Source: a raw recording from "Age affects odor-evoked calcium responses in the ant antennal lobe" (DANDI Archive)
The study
The authors image odour responses in the antennal lobe of living clonal raider ants (Ooceraea biroi), about two weeks or two months old, and ask whether odour coding differs with age. Ants receive five general odorants or two alarm pheromones, at 3% or 48% in paraffin oil, or the solvent.

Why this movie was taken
It is one of many recordings in that collection, not chosen for what it shows. An 18-day-old worker is given 48% propionic acid, a general odorant, triggered from 2.4 to 7.4 s. GCaMP6s (ObirOrco-QF2, 15xQUAS-GCaMP6s) reports calcium in Orco-positive olfactory sensory axons in the glomeruli. Right antennal lobe, up lateral, right anterior (the picture may be rotated or mirrored). Two-photon, 40 volumes 1.21 s apart, 0 to 47.18 s; 0.385 µm per pixel. Top row: mean of 4 planes 25-70 µm deep; bottom: 4 planes 85-130 µm. Left: fluorescence, contrast set separately for each row. Right: dF/F against the first 3 volumes, smoothed; dark grey none, brighter a rise, black a fall. Only 8 of 33 planes are used, so some glomeruli are missed. Planes are aligned in x and y only; depth motion can cause flicker or bright and dark mottling, and bleaching is uncorrected.

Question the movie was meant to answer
Does calcium in the glomeruli change with propionic acid in a young ant and, if so, where, when and for how long?

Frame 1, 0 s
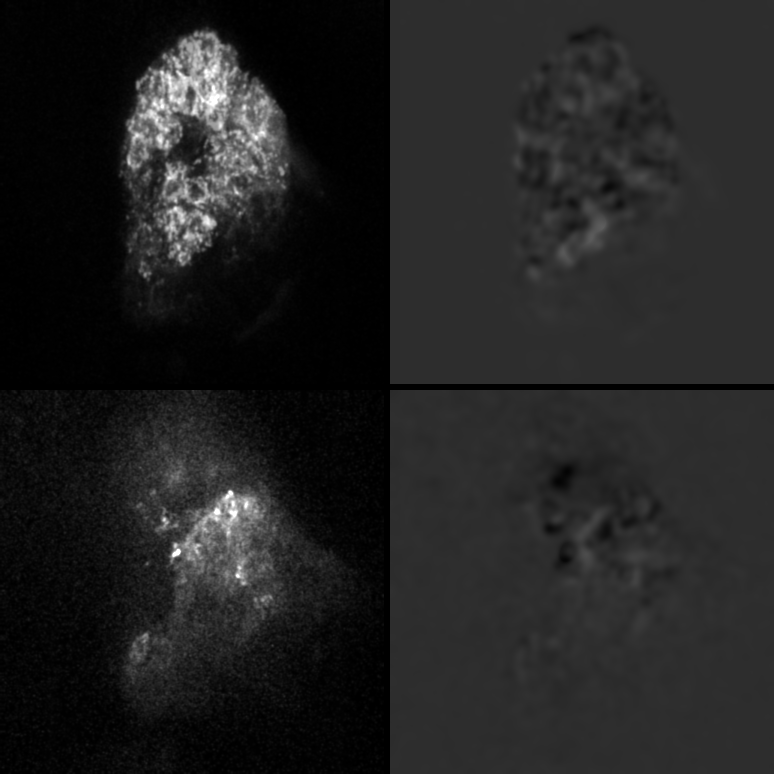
The antennal lobe is the ant's first olfactory relay. Each Orco-positive sensory neuron in the antenna generally pairs one odorant receptor with the Orco co-receptor, and axons sharing a receptor converge on a glomerulus; clonal raider ants have about 500. Odorant opens the receptor-Orco cation channel, spikes travel to the axon terminals, and calcium enters through voltage-gated channels to drive transmitter release onto projection neurons and local interneurons. GCaMP6s reports that presynaptic calcium, so a brightening glomerulus means its receptor class is firing. In other insects, small acids such as propionic acid are detected largely by ionotropic receptors, whose neurons this label may miss, so 48% vapour might recruit only a few labelled glomeruli.

The odour has not yet been triggered, so the lobe is at rest. Resting GCaMP6s outlines tightly packed, rounded glomeruli in the superficial planes, surrounding a dim core that is probably unlabelled neurite or tract. Deeper, the signal is weaker, with bright puncta along an arc and a faint separate glomerulus toward the medial side. The dF/F shows fine, mixed rises and falls, including a faint raised patch at the medial edge of the superficial cluster. Because this volume belongs to its own baseline, these are probably spontaneous fluctuation, slight movement or noise rather than a response.

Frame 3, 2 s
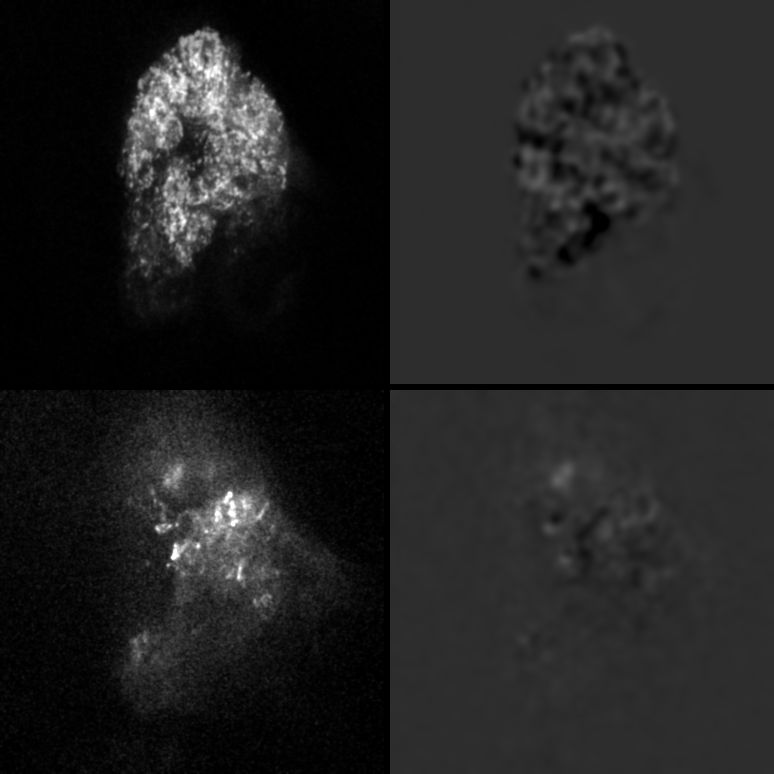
The lobe has probably shifted in depth, and there is no convincing sensory response yet. This volume coincides with the odour trigger, leaving almost no time for vapour to reach the antenna and drive spikes into the axon terminals. Between 1 and 2 s the superficial glomeruli change outline, the unlabelled core narrows, and the medial border of the cluster loses signal. Deeper, the medial glomerulus loses its crisp rim while a patch on the lateral side sharpens, and short fibre-like segments come into view, as expected if different tissue slid into the imaged planes. Muscle or haemolymph movement could displace the brain this way.

Presynaptic inhibition could also lower axonal calcium, but it would not rearrange the anatomy. The medial rise at 0 s now looks like the counterpart of this drop, because all three volumes form the baseline. That mixed baseline may leave false rises and falls along the medial border later.

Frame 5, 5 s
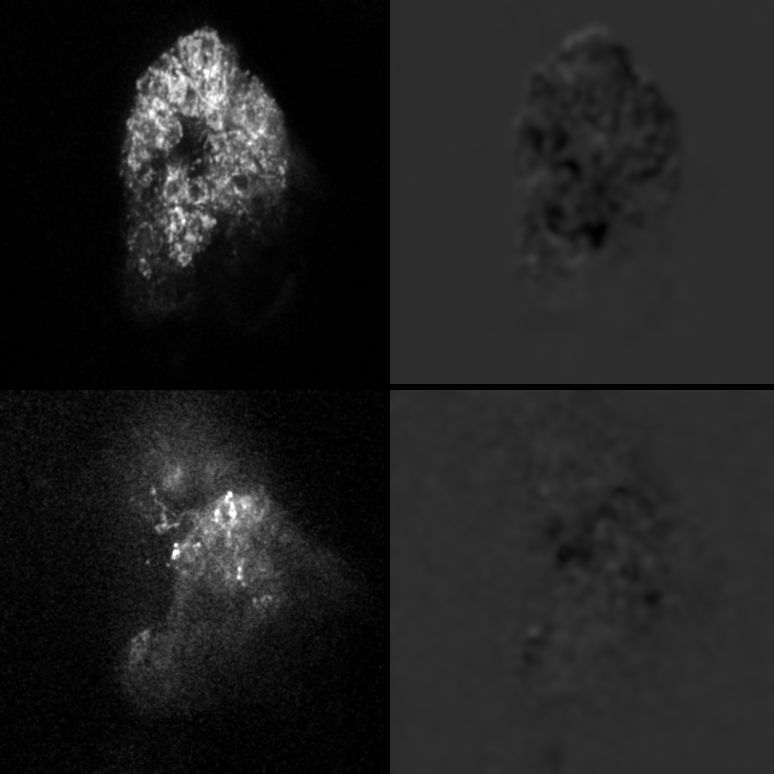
The labelled sensory axons show no convincing calcium rise about 2.4 s after the odour trigger; instead, the lobe appears to return toward its starting depth. At 4 s the superficial cluster still has the displaced pattern, with strong mottling and an even larger loss along its medial border. By 5 s the unlabelled core has widened again, ring-like glomeruli reappear medial to it, and most of the mottling collapses within one volume. Deeper, the medial glomerulus regains a clearer rim and the lateral patch falls back. That reversal supports the earlier reading of brain movement.

A weak fall of about 5% remains across the superficial glomeruli, strongest in posterior and medial patches. Inhibition of axon terminals by GABAergic local interneurons is possible, but bleaching and the mixed baseline probably suffice. Late vapour is a less likely reason for the missing rise, because in this ant's 3-hexanone recording the deep glomeruli had already brightened strongly by this time. More probably, few of the sampled receptor classes are excited by propionic acid.

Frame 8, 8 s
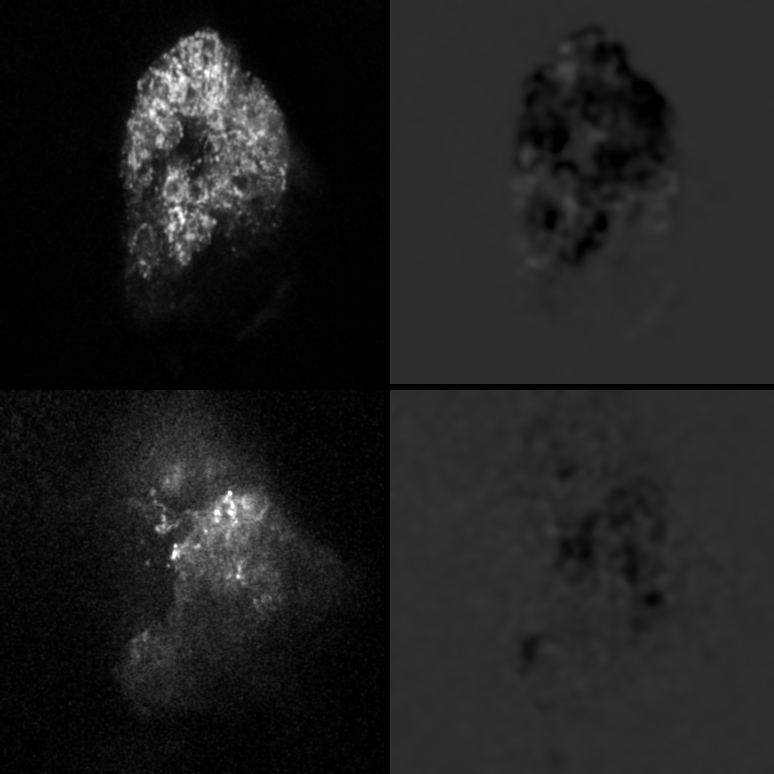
The labelled sensory axons still show no sustained calcium rise, although the odour command has now run its full course. Instead, the superficial glomeruli dim broadly by 8 s, most clearly along the anterior-lateral flank and in posterior and medial patches. Their mean signal is then about 12% below the start, and deeper tissue is about 9% below. The fall is slight at 6 s, then turns into coarse mottling at 7 s, with raised posterior patches and a deep medial loss. Those raised patches largely fade by 8 s, so they probably reflect another brief brain movement rather than receptor firing.

The glomerular outlines at 8 s closely match those at 6 s, yet the cluster is about 6% dimmer. A depth shift should redraw the outlines, and bleaching, which I favoured earlier, should not deepen this fast. Reduced axonal calcium is therefore a real possibility. It could come from GABAergic presynaptic inhibition, or from odorant suppressing the spontaneous activity of the receptors; in flies some odorants do the latter and lower GCaMP signal in the glomeruli (PMC5676773). Persistence in further depth-matched volumes would strengthen this.

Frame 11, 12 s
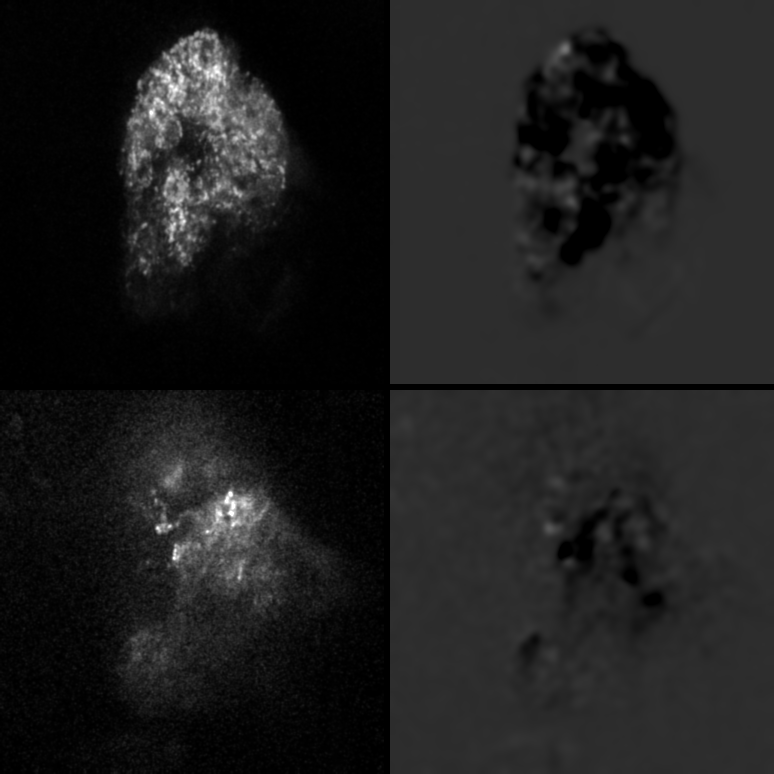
The Orco-positive axons probably now hold less calcium than at rest: propionic acid is followed by a broad decrease rather than a rise. The superficial mean drops from about 12% below the start at 8 s to 18% by 10 s, then more slowly to 21% at 12 s, in largely the same places: the anterior-lateral flank, a band from the core to the medial tip, and posterior patches. A posterior-medial strip is spared. Glomerular outlines stay similar from 8 to 11 s, and the signal is about 12 to 20% lower than in the earlier volumes with the most similar anatomy, so movement alone fits poorly. In this dataset a similar broad dimming follows propionic acid in this ant's other trial and in two other ants, whereas a recording with ethylpyrazine in another ant dims much less.

GABAergic local interneurons could suppress calcium entry at the terminals, as they do in flies (PMC6957311), perhaps driven by neurons this label misses. Alternatively, the concentrated acid could silence spontaneous firing in the antenna. The movie cannot separate these.

By 12 s outlines blur and deep puncta smear, so the new dark spots in the deep planes and the small posterior-lateral rise are probably movement.

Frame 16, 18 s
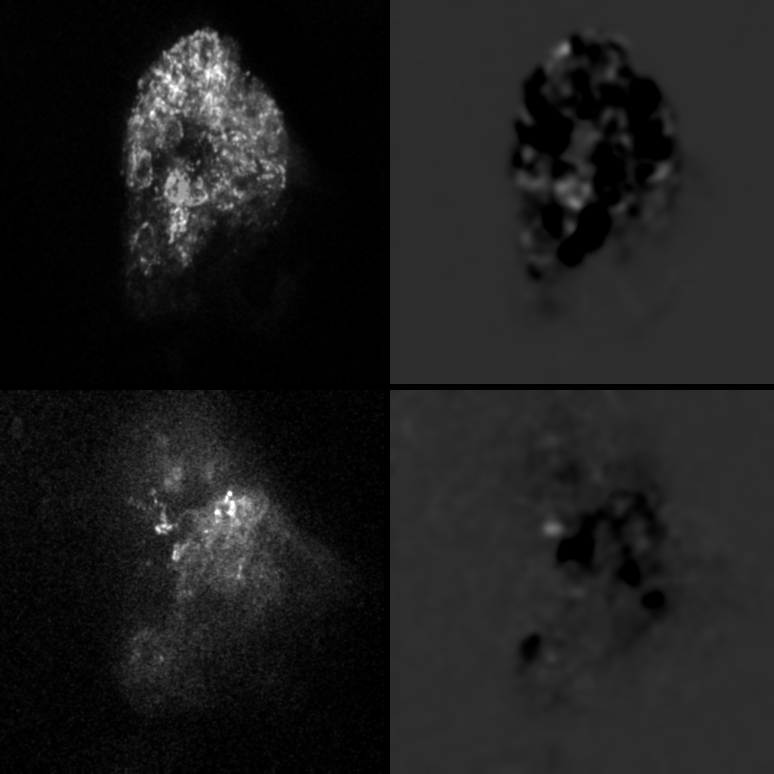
The Orco-positive axons reach their lowest calcium signal about 14 to 15 s, some 7 s after the odour command ended, and stay near that floor through 18 s. The superficial mean is then 22 to 25% below the start and more than three quarters of the cluster is dimmed. Between 16 and 18 s the fall breaks into sharper patches as ring-like outlines return along the posterior side, which is movement, but the overall level hardly changes while the anatomy does. That favours a true decrease beneath the movement. GABAergic inhibition tied to a 5 s odour would probably have begun to relax by now, so such a slow course fits acid lingering at the antenna, or slow recovery of the receptors or terminals, somewhat better.

One glomerulus just medial to the core brightens modestly, to about 14% above the start by 18 s, and fills in from its ring-like form. It could be a late sensory response, but its changed outline and an anterior neighbour coming into view suggest different tissue in the imaged planes. Its interior looks evenly flat and may be saturating the detector, so its true brightness may be underestimated. Deeper, the dark spots persist while waxing and waning beside a small posterior rise, which also fits displaced puncta better than silenced axons.

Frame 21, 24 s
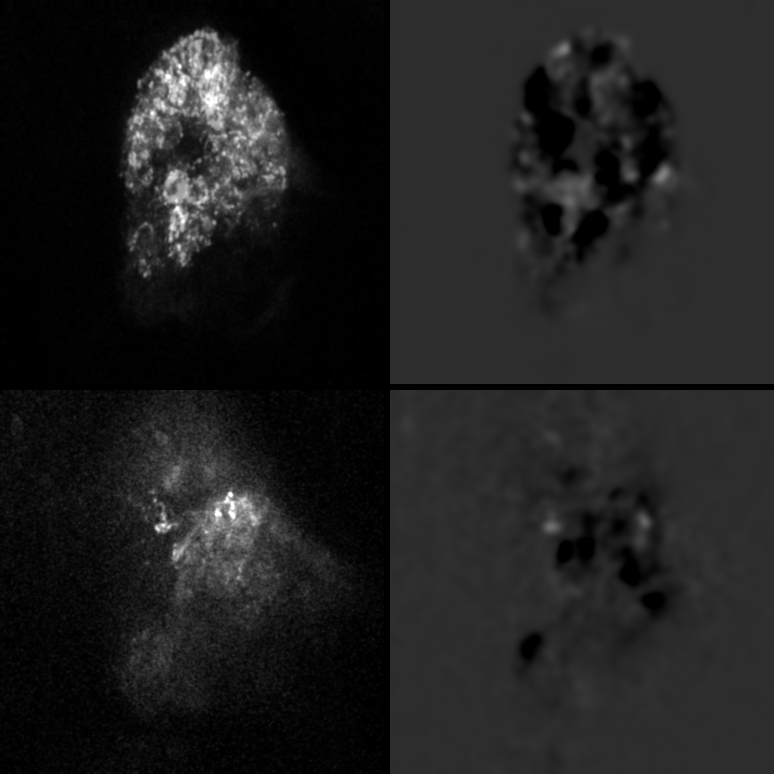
The Orco-positive axons begin to regain calcium signal across much of the superficial cluster, about 12 to 17 s after the odour command ended, while the lobe shifts between nearby depths. The superficial mean climbs from about 22% below the start at 18 s to 13% below at 24 s. It rises through 22 and 23 s, when the anatomy is displaced, as well as at 24 s, and 24 s is about 10% brighter than 19 s although their outlines match closely. The lateral glomeruli return to about their starting level by 24 s and the anterior-lateral flank regains part of its loss. Bleaching cannot produce a rise, so the earlier dimming was probably mostly a reversible fall in axonal calcium that is now relaxing.

Movement still shapes the detail. Along the medial tip, the fall shrinks at 19 s, returns from 21 to 23 s, then shrinks again at 24 s as the glomerulus medial to the core looks ring-like and a thin fibre shows anterior and medial to the cluster. The patch posterior-lateral to the core does not recover in either position. The medial glomerulus stays modestly raised without a clear peak, and a small anterior-edge rise strengthens; neither follows the odour closely enough to call sensory. Deeper dark spots largely persist.

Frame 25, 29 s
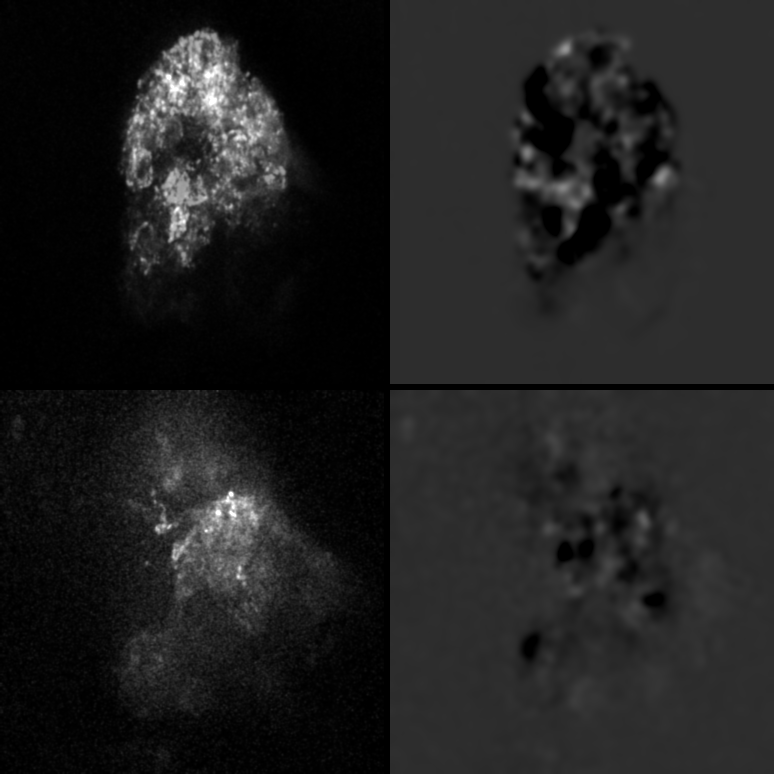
The Orco-positive axons hold and slightly extend their recovery, and still give no rise that can be tied to propionic acid about 22 s after the odour command ended. The superficial mean stays between 10 and 14% below the start although the lobe moves again, so the gain seen by 24 s was not a product of one favourable depth. The lateral glomeruli sit near their starting level and the anterior-lateral flank, down by more than a third at the trough, is now about 15% below.

The medial-tip loss does extend again by 25 s and is broad at 29 s, while the glomerulus medial to the core changes from ring-like to filled in and the thin fibre fades. These changes accompany each other as they did in earlier depth shifts, so there brain movement remains the simplest cause. A modest rise joins this glomerulus to the posterior edge and strengthens slightly by 29 s. GCaMP6s would largely decay within seconds of firing, so a true signal would require ongoing activity; but a ring-like posterior glomerulus also comes into view, favouring displaced tissue.

The posterior-lateral patch beside the core stays about a quarter below its start. Unequal recovery could mean that some receptor classes remain suppressed, or that tissue there is lastingly displaced. Deeper, one dark spot weakens as nearby puncta appear, suggesting movement.

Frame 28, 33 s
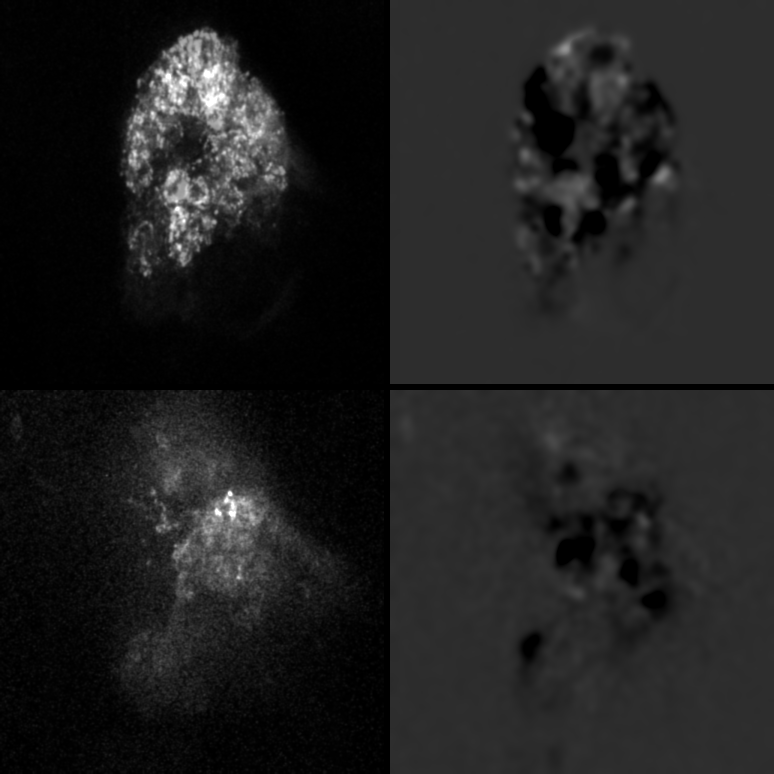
The lobe appears to slide back toward the depth it occupied at 24 s, while the Orco-positive axons approach a plateau about 8 to 10% below their starting signal, some 25 s after the odour command ended. The medial-tip loss shrinks from 30 to 33 s, while the glomerulus medial to the core changes from filled to ring-like, a second small ring sharpens anterior to it, and the thin fibre returns. Deeper tissue goes the other way: two dark spots merge, another forms where a punctum has faded, and the medial glomerulus loses its rim. Calcium returning to rest would not redraw these structures, so tissue movement explains these local changes.

It does not explain the overall level: at 33 s the cluster is about 5% brighter than at 24 s, with closely matching outlines, so part of the gain is release from the earlier fall. The lateral glomerular patch, now slightly above its start, has risen steadily from its trough through several depth shifts, which fits recovery better than movement alone.

The medial glomerulus stays modestly raised in either position, so the back-and-forth shift alone does not explain it; slow residual displacement or weak ongoing firing remains possible. The posterior-lateral loss barely changes.

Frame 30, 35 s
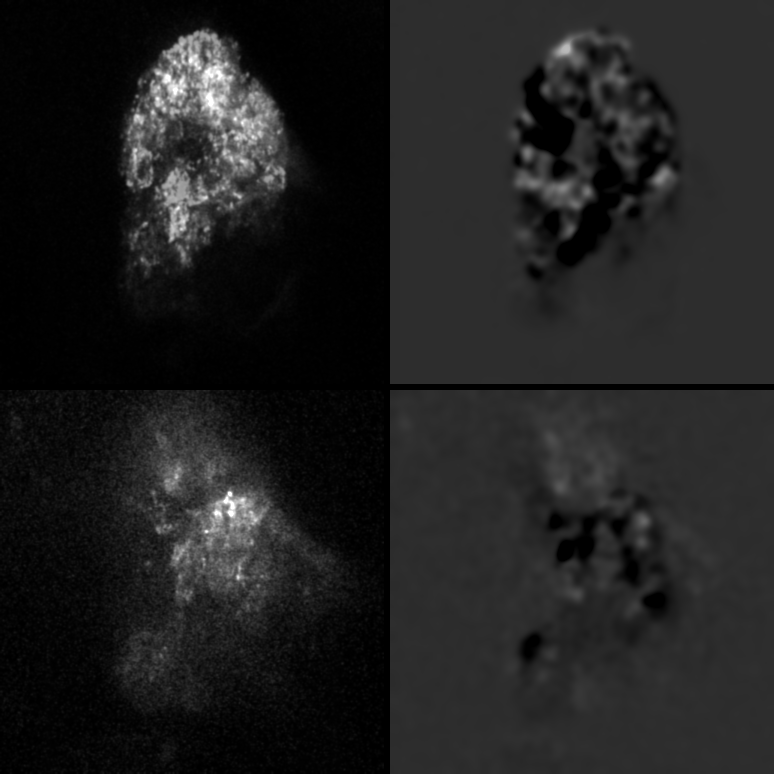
The lobe appears to reverse again toward the depth it held at 29 s, and the Orco-positive axons keep their recovered level about 28 s after the odour command ended. Over 34 and 35 s the medial-tip loss spreads along the anterior-medial border, the glomerulus medial to the core changes from ring-like to filled, and the small ring anterior to it disappears. A ring-like glomerulus sharpens on the posterior side at the same time. The superficial mean nevertheless stays about 9% below the start, as at 33 s. The lobe's overall signal therefore depends little on this shift, which mainly exchanges local gains and losses.

In the deep planes, a faint, diffuse rise becomes clear from 34 s directly beneath the lateral part of the superficial cluster, replacing a dark spot. A late sensory response could brighten glomeruli there, but this rise lacks clear glomerular borders and accompanies the redrawn anatomy, so the cluster's lower tissue has more likely moved into those planes. The lateral superficial patch breaks into fine mottling but keeps its average near the starting level, so it is recovered rather than newly excited. The posterior-lateral loss persists.

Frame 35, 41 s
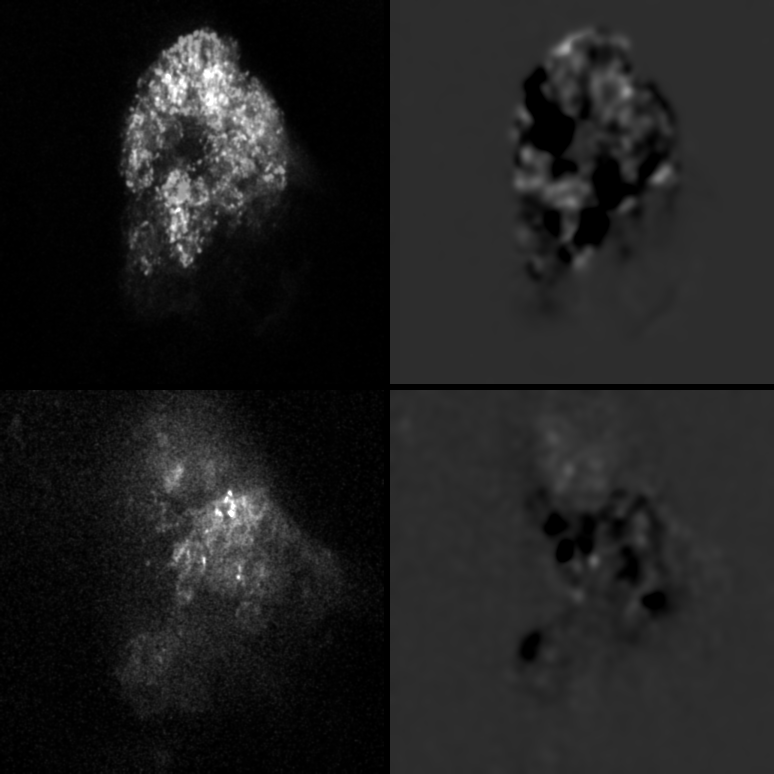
The lobe rocks back and forth in depth over this interval, and the Orco-positive axons stay on their recovered plateau with no new odour response about 34 s after the command ended. The medial-tip loss shrinks at 36 s, spreads again through 38 and 39 s, then retreats at 40 and 41 s, when a small rise appears at the tip. By 41 s the glomerulus medial to the core looks rounder and less filled, the medial strip is brighter, and the posterior ring-like glomerulus has lost its rim. Two reversals within about 6 s, each redrawing anatomy, suggest muscle or haemolymph movement rather than receptor firing. The superficial mean stays 9 to 10% below the start throughout.

A ring-shaped lateral rise is clearer at 36, 40 and 41 s, so its outline probably follows this movement, although the average there is steady. The deep diffuse lateral rise persists, waxing and waning without glomerular borders. The posterior-lateral patch remains about 30% down and the band anterior to the core about 25% down in both positions, while the anterior-lateral flank is back near its starting level. Uniform bleaching would not spare one and dim the others, so lasting displacement or calcium that stays low in some glomeruli is likelier.

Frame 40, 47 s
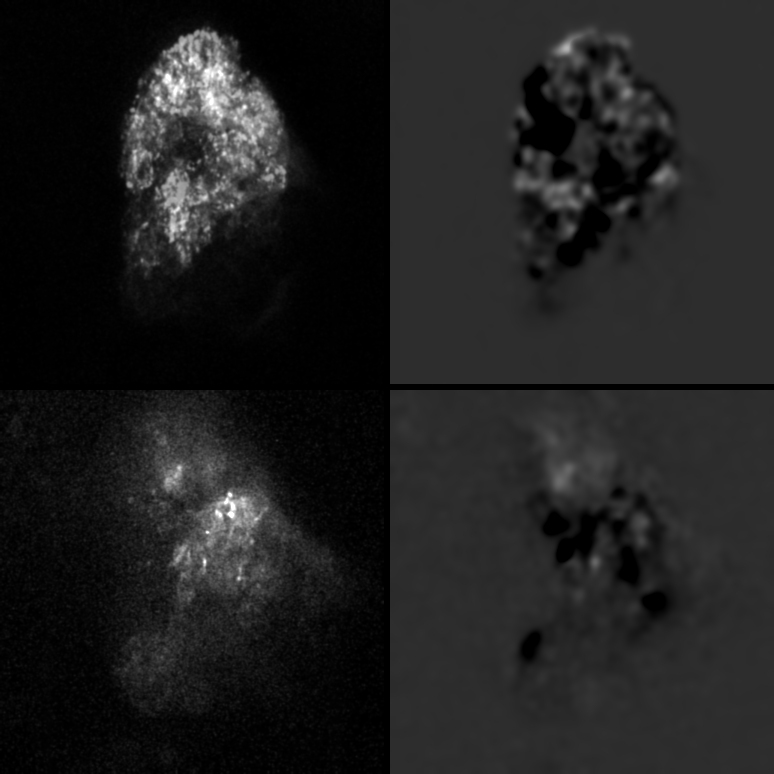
The recording ends with the lobe still rocking in depth and the Orco-positive axons partly recovered from a broad decrease, with no calcium rise that can be tied to propionic acid, about 40 s after the odour command ended. The superficial mean finishes about 10% below the start, compared with about 25% at its lowest. The medial-tip loss spreads at 42 and 44 s, retreats through 45 and 46 s, then spreads again at 47 s as the posterior ring-like glomerulus regains its rim. The deep diffuse lateral rise is strong at 44 s, nearly fades at 46 s and returns at 47 s. It thus largely follows the same cycle, strengthening the case that displaced tissue produces it.

The lateral glomeruli and anterior-lateral flank have returned to about their starting level, but the posterior-lateral patch and the band anterior to the core have not. A lasting shift may explain those, or receptor classes there may remain suppressed; bleaching alone would not choose between neighbours. The labelled receptor classes sampled here seem to be suppressed rather than excited by this acid, with ionotropic-receptor neurons probably detecting it instead; however, movement could hide a weak rise, and unsampled glomeruli may have responded.

